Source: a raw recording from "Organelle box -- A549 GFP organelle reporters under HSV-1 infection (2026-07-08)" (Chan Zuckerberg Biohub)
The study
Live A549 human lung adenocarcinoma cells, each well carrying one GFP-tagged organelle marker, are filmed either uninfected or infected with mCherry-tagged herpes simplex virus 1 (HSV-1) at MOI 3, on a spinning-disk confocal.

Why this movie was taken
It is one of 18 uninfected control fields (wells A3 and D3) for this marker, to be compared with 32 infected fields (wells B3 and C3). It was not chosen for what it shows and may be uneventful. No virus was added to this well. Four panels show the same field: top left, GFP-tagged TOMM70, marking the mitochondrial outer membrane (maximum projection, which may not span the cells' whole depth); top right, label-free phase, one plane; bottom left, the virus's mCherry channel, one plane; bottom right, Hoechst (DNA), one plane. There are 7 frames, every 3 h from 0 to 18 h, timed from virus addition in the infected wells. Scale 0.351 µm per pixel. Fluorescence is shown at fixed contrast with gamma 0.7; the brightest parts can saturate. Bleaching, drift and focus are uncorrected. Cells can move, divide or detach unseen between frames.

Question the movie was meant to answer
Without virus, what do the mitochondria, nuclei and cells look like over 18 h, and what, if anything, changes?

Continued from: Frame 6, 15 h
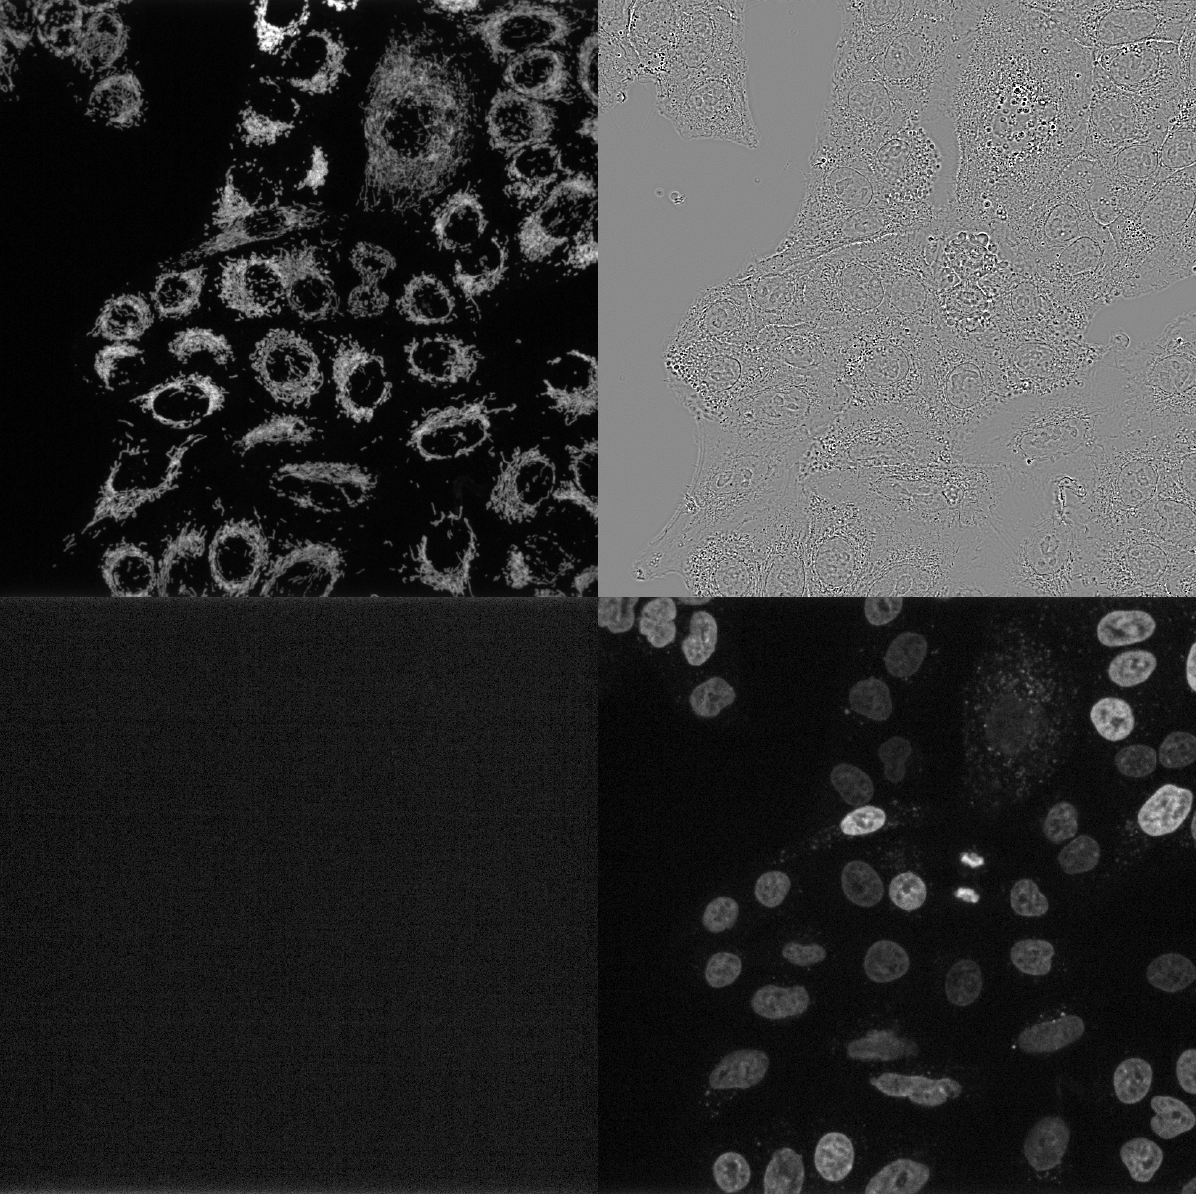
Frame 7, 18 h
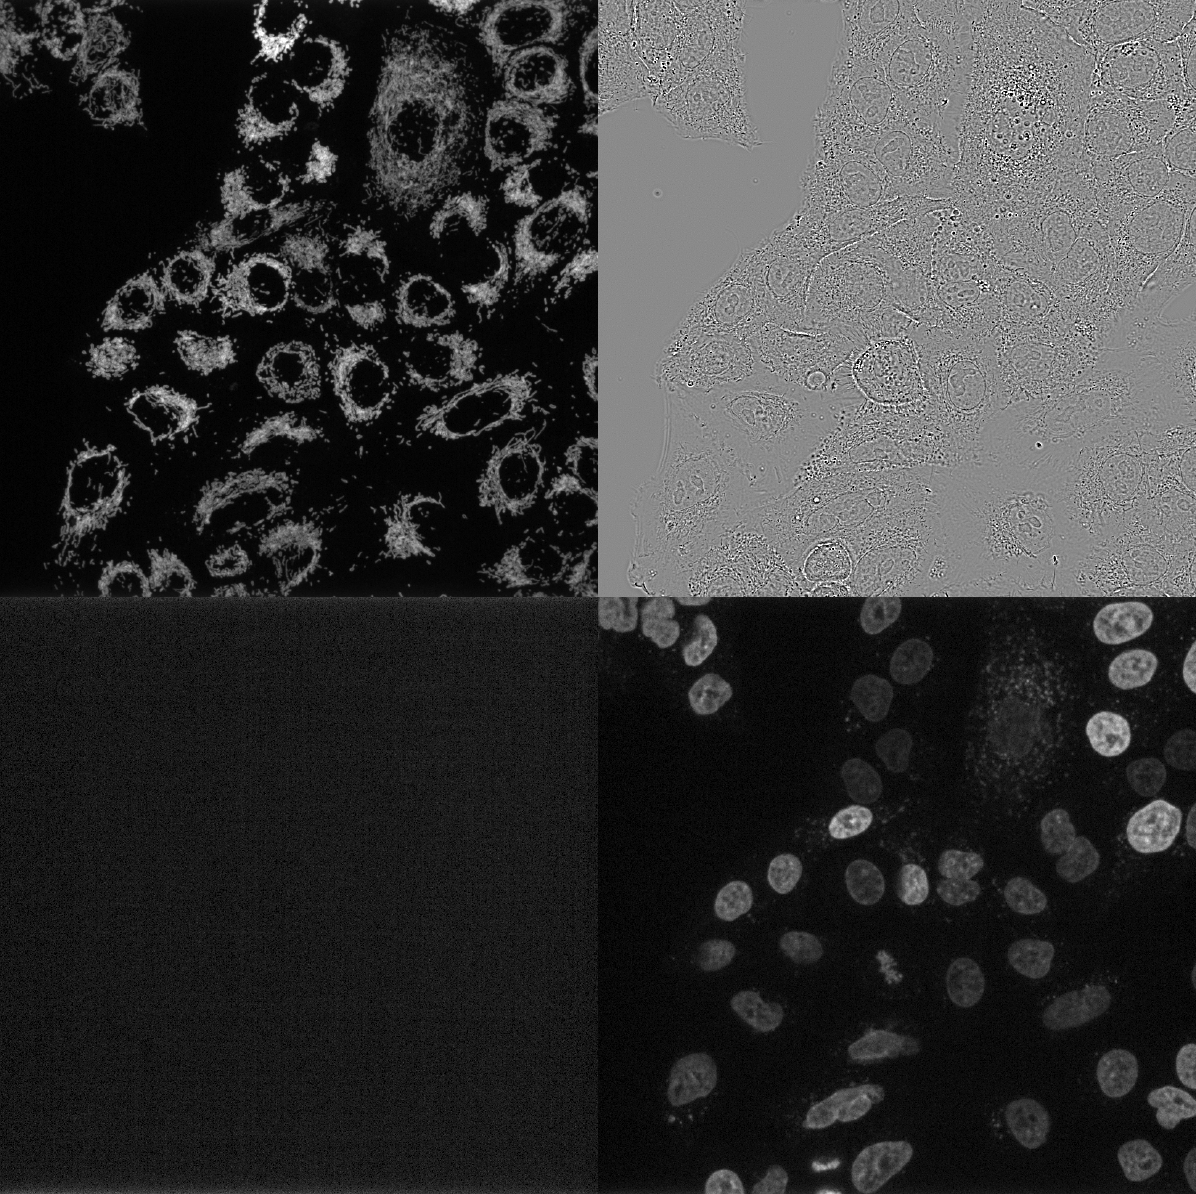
These uninfected cells are still proliferating at the last time point while earlier daughters rebuild. In mid-island, a cell with an interphase nucleus at 15 h has rounded, with irregular condensed chromosomes typical of prometaphase. Its TOMM70-labelled mitochondria form a ring of short tubules but are not reduced to dots, again suggesting incomplete mitotic fission. At the lower edge another rounded cell has a compact chromatin bar, and a second set lies about 9 µm away at the field border, so it is probably in anaphase or telophase.

The pair dividing at 15 h has rebuilt decondensed nuclei that now nearly touch, with mitochondria gathered on their outer sides. Reattachment and spreading may have brought the daughters together; failed cytokinesis leaving one binucleate cell is not excluded.

One irregular elongated nucleus has travelled about 25 µm with its mitochondria. The giant cell keeps its long network. With no mCherry signal throughout, rounding, perinuclear clustering and mitochondrial shortening are not by themselves signs of HSV-1 infection.

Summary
Uninfected A549 cells grow, migrate and divide here while they keep rebuilding a mitochondrial network that TOMM70 outlines. Elsewhere, fusion, DRP1-driven fission and motor transport are known to shape such networks, and mitosis shifts the balance toward fission.

At 0 h the cells were in interphase, with mostly threadlike, perinuclear mitochondria. By 3 h several had moved, drawing tubules out along their axes. The first clear mitosis appeared at 6 h. At 9 h early condensation, metaphase, anaphase and separated daughters were present together; cells in metaphase and anaphase were rounded or retracted, with mitochondria shortened to differing degrees. By 12 h most of these cells had given way to spreading daughters with interphase nuclei. Further divisions followed at 15 h, when mitochondria were shared across an hourglass-shaped cell, and at 18 h.

Nuclei in view rose from about 25 to just under 50, through division and some entry from outside. Cell-free area shrank from roughly a third of the field to about an eighth. The giant flat cell kept its long network and did not divide.

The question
Without virus, interphase cells keep mostly tubular, perinuclear mitochondria for 18 h, and most nuclei stay smooth ovals, with a few lobed or irregular ones throughout. The main changes are migration, crowding and proliferation. Mitochondria shorten, often only partly, and cells round during mitosis (6, 9, 15 and 18 h), and later frames show spread daughters with tubular networks (12 and 15 h). No mCherry signal or widespread cell loss appears; in one infected field the same channel brightens from about 6 h, so its absence here is informative.

The movie answers clearly for overall appearance in this field, but only partly for dynamics: 3 h gaps hide most divisions and all individual fission and fusion events. TOMM70 brightness trends are unreliable because bleaching and focus are uncorrected. One field cannot represent all 18 controls, and any viral effect needs the infected fields.

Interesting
1. The giant cell never divides, and has a dim nucleus, cytoplasmic Hoechst puncta and central granules in every frame shown. It may be senescent or polyploid, with puncta in mitochondrial nucleoids or lysosomes. The phenotype is clear; its cause is uncertain. Senescence-associated β-galactosidase, EdU, DNA-content measurement, and anti-DNA and LAMP1 staining would test this.

2. Hoechst brightness does not simply track the cell cycle. A persistently dim mid-island nucleus probably enters mitosis at 18 h, whereas two bright nuclei nearby dim over time but stay brighter than most neighbours without dividing. Cells may differ in dye uptake or ABCG2 efflux; A549 cells sorted for low Hoechst carry more ABCG2 transcript (PMC2234429). Confidence is moderate, since focal plane and tracking gaps matter. An ABCG2 inhibitor, z-stacks and DNA staining after fixation would test it.

3. Mitochondria often remain short tubules or threads in mitosis (9, 15 and 18 h), so fission may be incomplete, perhaps influenced by the TOMM70 tag. Mitotic shape may also vary by cell type: a study of lymphocytic leukaemia cells reported similar mitochondria in interphase and mitosis (reviewed in PMC8595210). I am fairly confident of the shapes, less of the cause. Minute-scale three-dimensional imaging, phospho-DRP1 (S616) staining and comparison with untagged cells would help.

